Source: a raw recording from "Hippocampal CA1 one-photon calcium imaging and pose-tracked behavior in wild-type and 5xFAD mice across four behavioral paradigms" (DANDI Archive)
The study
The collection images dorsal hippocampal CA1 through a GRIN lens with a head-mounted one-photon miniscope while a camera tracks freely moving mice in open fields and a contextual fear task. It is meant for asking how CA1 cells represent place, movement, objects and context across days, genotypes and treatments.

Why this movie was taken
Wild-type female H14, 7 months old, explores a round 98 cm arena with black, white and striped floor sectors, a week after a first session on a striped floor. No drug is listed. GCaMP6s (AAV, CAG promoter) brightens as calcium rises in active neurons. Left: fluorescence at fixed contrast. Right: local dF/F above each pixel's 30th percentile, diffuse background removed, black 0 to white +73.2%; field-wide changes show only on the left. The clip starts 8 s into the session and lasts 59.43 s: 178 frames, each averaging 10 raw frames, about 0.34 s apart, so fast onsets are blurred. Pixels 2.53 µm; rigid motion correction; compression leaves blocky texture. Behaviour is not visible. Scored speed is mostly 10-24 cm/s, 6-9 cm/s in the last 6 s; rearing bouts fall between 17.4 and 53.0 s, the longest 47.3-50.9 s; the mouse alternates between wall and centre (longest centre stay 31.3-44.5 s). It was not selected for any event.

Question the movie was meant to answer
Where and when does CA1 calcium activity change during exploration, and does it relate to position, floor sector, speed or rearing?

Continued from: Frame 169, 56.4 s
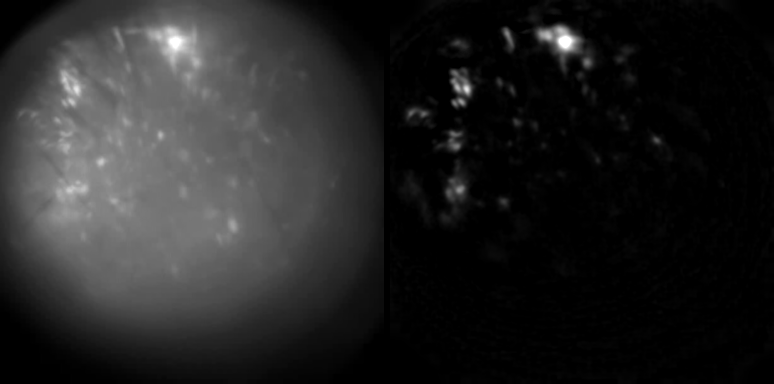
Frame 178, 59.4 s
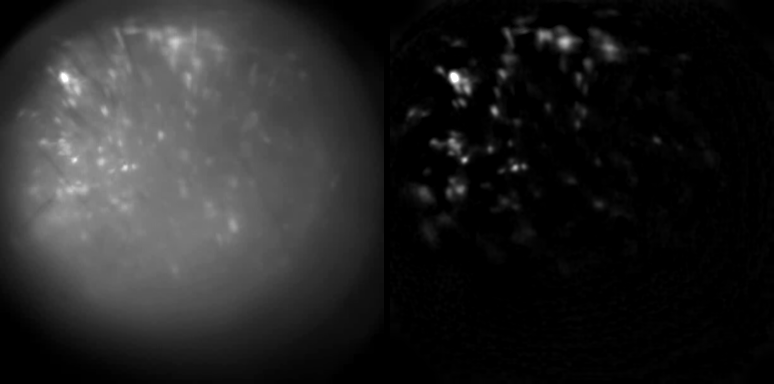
CA1 activity spreads out again across many cells as the second marginal event recovers. Its core leaves the top of the dF/F range by about 58.4 s and breaks into smaller foci, while a patch roughly 100 µm farther along the margin builds from about 58.1 s. Recruitment continues as the core decays, which suits a slow, patchy microwave, though no front is seen crossing between them.

At the first event's site, one compact, probably single cell reignites from 56.7 s and is near the top of the range from 58.4 s, also in raw fluorescence, while its neighbours hold or dim. It sits exactly where the neighbour of the first bright marginal cell fired at 5-12 s, so it is probably the same cell. That first cell stays dark, so the pair need not fire together.

In the dense cluster, a short row of foci emerges from 57.1 s and strengthens by 58.4 s; two separate cells then rise by 59.1 s. This staggering suggests separate drives, although slight refocusing could sharpen weaker foci. The mouse is by the wall, slow and not rearing, which weakens the reduced-movement explanation for the earlier dimming. Position remains a plausible driver, but without her path it stays untested.

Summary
CA1 neurons fire sparsely under CA3 and entorhinal drive and local inhibition, and GCaMP6s turns that firing into slow calcium signals. Throughout the movie, small groups of cells lit and faded at staggered times while many neighbours stayed dark; the active pattern resembled itself for about 5 s and was unrelated after 10 s. Two marginal sites about 270 µm apart stood out. Both flared together at about 4-8 s, one leaving a bright cell and its neighbour active past 12 s, and the other flared again at 13-17 s. Separate cells fired between, with broad recruitment near 20 s. From 38 s a glow at the first site became an intense event. Its peak migrated about 130 µm along the margin and inward between 40 and 52 s (fast to 43 s, then roughly 10 µm/s) as its outer part recovered. The second site ignited at 53 s, peaked near 54.4 s and was fading by 59.4 s as separate cluster cells rose. Ordinary turnover therefore continued alongside slow, confined calcium events that may be abnormal. Raw fluorescence also sank about 20% across the field, probably mostly bleaching.

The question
Partly. The movie shows clearly where and when calcium changes: scattered turnover through the dense half of the field, plus the two marginal sites. No consistent behavioural relation emerges in this minute. Ensembles changed within the centre stay (31.3-44.5 s). Two black-sector visits ten seconds apart recruited different cells, as did well-separated visits to the other black sector and the striped sector, so no sector ensemble is evident, though visits were few and brief. The number of active cells did not follow speed. It rose after the rearing bouts at 17.4-19.8 s but fell or barely changed around others. The first event formed before the 41.6 s bout; the second began late in the 51.4-53.0 s bout. Place coding cannot be tested without her path and repeat visits.

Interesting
1. The first event resembles the calcium microwaves reported after viral indicator expression: plateau-like and moving at 5-25 µm/s, though those span 200-300 µm (PMC11265795) and this one about 110-160 µm. That report used the synapsin promoter, not CAG. Another wild-type mouse in this dataset shows a smaller local event; an earlier clip of this mouse, mostly still, shows none of this size. Strong clustered firing or astrocytes could contribute. Confidence is fairly high that it moves slowly, low on the cause. Lower viral titre, transgenic GCaMP and simultaneous field recordings would test this.

2. Activity returned to the same marginal sites. The first was active at 4-12 s and from 38 s, and one cell beside the first bright cell fired at 5-12 s and again from 57 s. The second flared at 6, 15, 49 and 54 s, strongest last. These may be excitable foci or cells whose place fields she revisited. Confidence is high for the sites, moderate for that one cell. Cell tracking across laps, sessions and rest could separate these.

3. A few cells, including one far from the cluster, stay bright in raw fluorescence but change little in dF/F. They may overexpress GCaMP, hold high calcium or be tonically firing interneurons. Confidence is high for the pattern, low for the cause. Post hoc staining for interneuron markers and nuclear GCaMP filling would help.

